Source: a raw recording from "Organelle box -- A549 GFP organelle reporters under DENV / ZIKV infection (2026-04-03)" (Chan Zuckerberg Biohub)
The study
Live A549 human lung adenocarcinoma cells, each well carrying one GFP-tagged organelle marker, were imaged in 3D every 6 hours on a spinning-disk confocal, either uninfected (two wells) or infected with dengue or Zika virus. The collection allows organelle appearance and cell state to be compared across these conditions.

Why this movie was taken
It is one of 16 uninfected control fields for this marker, from well A2; nobody chose it for what it shows, and it may be uneventful. Left: GFP-tagged NCLN, a marker for endoplasmic reticulum, as a maximum projection that may not span the cells' whole depth, shown with gamma 0.7; the brightest parts can saturate. Right: label-free phase of the same field, one plane. There are only 4 frames, at 0, 6, 12 and 18 h after the first; cells can move, divide or detach unseen between them. Scale 0.352 µm per pixel. Display contrast is fixed across this marker's movies; bleaching, drift and focus are not corrected. No channel reports infection, and no virus was added to this well. Fields of one well may overlap and are not independent replicates.

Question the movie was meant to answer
Without virus, what do the NCLN signal, cell shape and cell coverage look like over 18 h, and does any of them change?

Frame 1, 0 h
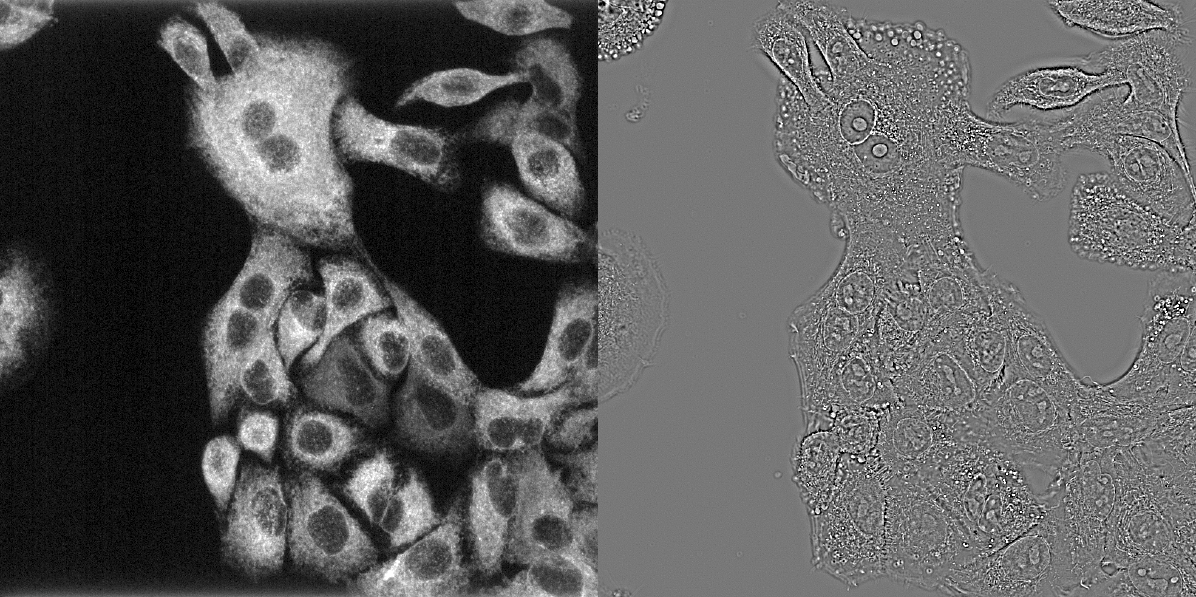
These uninfected A549 cells, a lung adenocarcinoma line, form a loose epithelial sheet with open substrate still available to spread into. NCLN (nicalin) is an ER membrane protein. In other work it joins TMEM147 and NOMO at the Sec61 translocon, where multi-spanning membrane proteins are inserted. Dengue and Zika viruses remodel ER membranes to build replication sites, so this virus-free well shows how much the ER and cell coverage vary on their own.

The ER now looks ordinary: NCLN-GFP fills the cytoplasm as a fine meshwork, is often densest around the nucleus, thins toward the cell margins and is largely excluded from nuclei. The cells differ greatly, though. Two neighbours within the island are much dimmer, probably through lower tagged-protein expression, although a projection missing part of their depth could contribute. One huge, flat cell holds two nuclei with large, rounded nucleoli in phase, probably after failed cytokinesis, though fusion is possible. Phase-bright beads line its edge and could be vesicles, droplets or small blebs.

Inner cells are packed and polygonal, while several at the sparse side are elongated with tapering processes. Two small, compact, bright cells at the island's free edge could be rounding, newly divided or poorly attached; one frame cannot tell.

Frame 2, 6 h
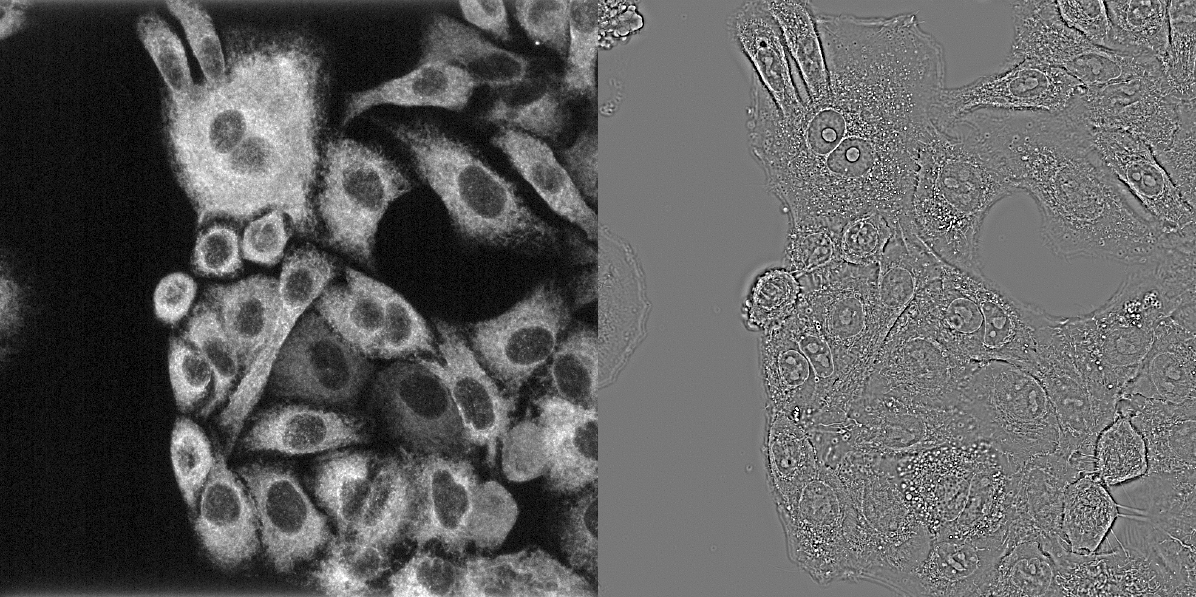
The sheet is closing its internal gap through spreading and rearrangement, while the ER looks much the same. The enclosed pocket beside the giant cell has shrunk from roughly 2,200 to 1,200 µm², bordered by broad cells. Most of the common displacement is a 10 µm field shift, but on the same patch of substrate cell coverage still rises from about 65 to 71%, so the closure is real. The giant cell is still binucleate, but thin, smooth lamella has replaced most of its beaded margin, so those beads were probably transient blebs or vesicles.

Two cells in the packed region have rounded up and look refractile in phase, one trailing thin fibres still attached to the substrate. Their NCLN signal is even, without a clear nuclear shadow, which fits mitotic rounding with nuclear envelope breakdown, though detachment or limited projection depth could look similar. A third refractile cell sits at the free edge, knobbly and joined by a thin strand to one of two compact cells below the giant cell. Its NCLN is dense in a rim around a weak central shadow, so it may be a newly divided or poorly attached cell; its origin is unseen.

The two dim neighbours remain dim, favouring a stable expression difference.

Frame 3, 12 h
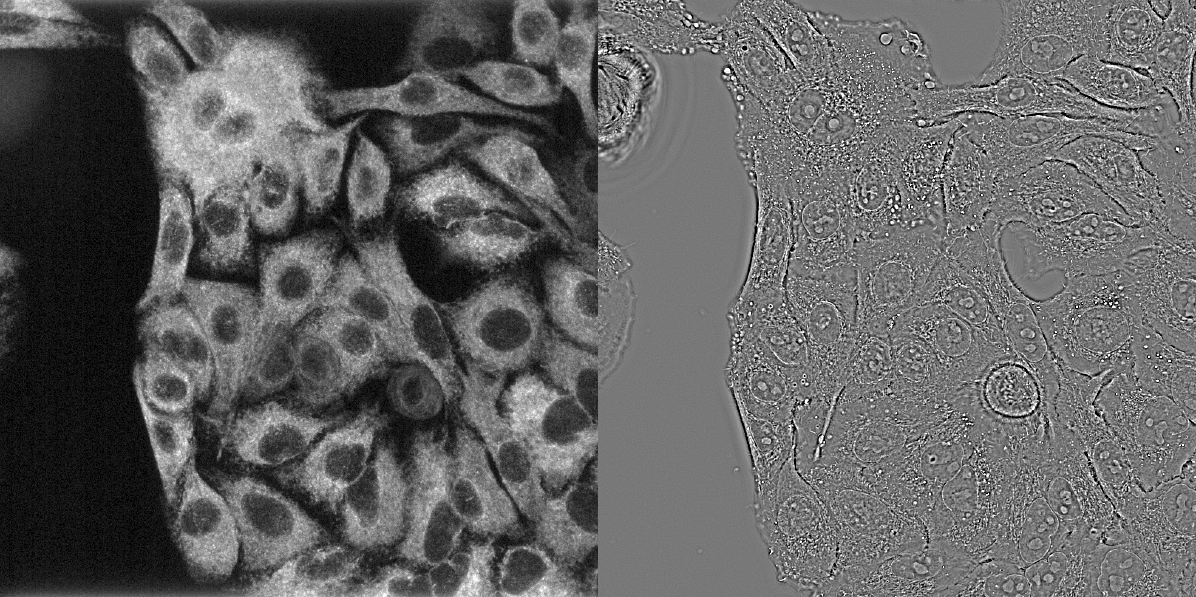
The sheet is filling in through probable division, respreading and rearrangement, and its ER stays ordinary. Coverage of the same patch of substrate has reached about 78%, and the internal bay is now a notch of a few hundred µm². The outer cleft also begins to close: a cell from a neighbouring group now reaches the sheet with a beaded process, touching it beside the giant cell. Under that process sits a very large rounded body, its NCLN only a blur, probably a rounded cell standing above the focal plane.

The two refractile cells in the packed region at 6 h are gone, and flat cells with closely spaced nuclei occupy that area. This favours mitosis followed by respreading, although detachment remains possible. The compact cells below the giant cell appear to have flattened, and an elongated cell lines the free edge.

A dim, rounded cell, about 20 µm across, sits near the position of one dim neighbour and is probably that cell in mitosis. Its NCLN forms faint concentric layers around a dark oval core, as expected if ER is kept out of the spindle region [PMC9066052]; phase does not resolve chromosomes. Two adjoining dim cells where the other dim neighbour lay could be its daughters, having inherited its low expression.

The giant cell remains binucleate, but beads have returned along its margin, supporting reversible blebs or vesicles.

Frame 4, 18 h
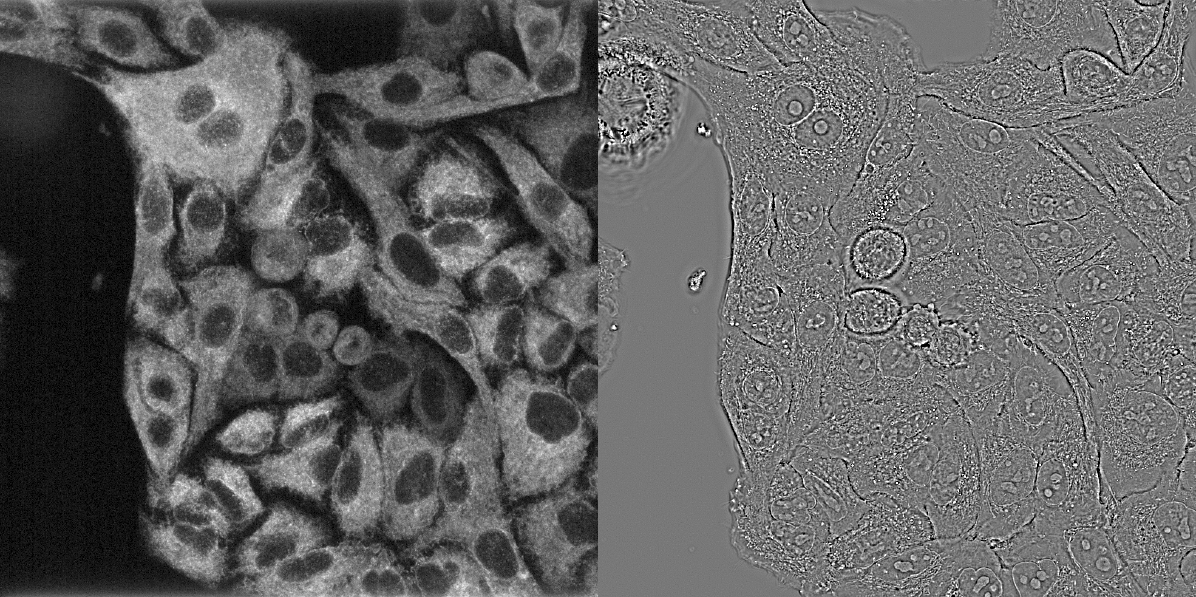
The sheet is still proliferating and has closed its internal gap, while its ER looks ordinary. The 12 h notch is now covered by spread cells, including an elongated one with a large nucleus. The contact across the outer cleft has become a bridge of flat cells joining the neighbouring group to the giant cell. Coverage of the same patch of substrate is now about 83%, though the outer edge and a pocket above the giant cell remain open. The very large rounded body beneath the bridge persists, which suggests something longer-lived than ordinary mitosis.

A cluster of refractile cells has rounded up below the giant cell. In two large ones NCLN fills the cell without a normal nuclear outline, or leaves an off-centre dark zone, probably early mitosis. Two small adjoining spheres, about 12 µm across, each have NCLN around a compact dark core, as expected of sister cells in telophase with ER gathering around condensed chromatin. Their bumpy outlines leave apoptosis possible.

The dim rounded cell from 12 h is gone, and two flat dim cells lie there, probably its daughters. With the earlier dim pair, this supports inheritance of low tagged-protein expression.

The giant cell stays binucleate and its beaded margin has smoothed again. Typical NCLN signal is about 15% below 0 h, which could be bleaching, focus or cells thinning as they spread. Without virus, rounding, edge shape and coverage all vary over 18 h, with no lasting ER reorganization visible.

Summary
A549 cells keep a sheet going by spreading, rearranging and dividing, while the ER carries membrane-protein synthesis throughout the cytoplasm. NCLN, known from other work as part of a translocon for multi-pass membrane proteins [PMC7505659], marks that network. At 0 h flat cells show a fine NCLN meshwork, mostly denser around the nucleus and thin at the margins, and open substrate separates parts of the sheet. By 6 h broad cells narrow the internal gap and refractile cells have rounded up, two of them probably for mitosis. At 12 h those are gone, the gap is a notch, a neighbouring group touches the sheet across the outer cleft, and a dim rounded cell holds faint NCLN layers around a dark core, as expected when ER is kept off the spindle. By 18 h the notch is covered, flat cells bridge the outer cleft, four dim flat cells occupy the area of the original two, and a new group has rounded up. The outer edge remains partly free. The giant binucleate cell persists throughout, probably without dividing. Flat interphase cells keep ordinary ER at every time.

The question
The movie answers much of it for this field. NCLN stays reticular, often perinuclear and nucleus-excluding in flat cells in all four frames, with no lasting reorganization. Its typical intensity falls gradually, by about 15% over 18 h, and three other uninfected fields fall by 9 to 16%, so the trend is shared; bleaching, focus and thinning of spreading cells cannot be separated. By contrast, a Zika-infected field shown at the same contrast gains dense NCLN masses beside nuclei at 12 and 18 h, so a large ER change would be visible. Rounded cells at 6, 12 and 18 h show different NCLN patterns, probably temporary and mostly mitotic. Cell shape changes through rounding, spreading and elongation. After the field's 17 µm shift is removed using marks on the substrate, cell coverage rises from about 65 to 71, 78 and 83%, and the enclosed gap shrinks from about 2,200 µm² to nothing. Cell migration, spreading and division all may contribute. Six-hour gaps hide individual divisions, and one field cannot represent the well or predict infected cells.

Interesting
1. Two dim cells at 0 h appear to become four by 18 h: a dim pair replaces one by 12 h, while the other site holds a dim rounded cell that gives way to a second pair. Low tagged-protein expression may be heritable, through silencing or clonal differences. Moderately sure, since lineage is inferred. Test with frequent tracking, then sort dim cells and compare tag sequence, transcript and total NCLN.

2. The giant binucleate cell has a beaded edge at 0 and 12 h but a mostly smooth one at 6 and 18 h. Its cortex may switch between blebbing or vesicle shedding and lamellar spreading. The change is clear; its cause is a guess, other cells bead too, and four frames cannot establish a rhythm. Test with membrane and actin reporters every minute, with and without a myosin inhibitor.

3. At 18 h two small, bumpy spheres adjoin, with NCLN around compact dark cores, beside larger rounded cells. They may be telophase sisters regaining ER around chromatin, or apoptotic cells. Weakly sure of division. Test with a DNA dye, caspase reporter and five-minute 3D imaging.

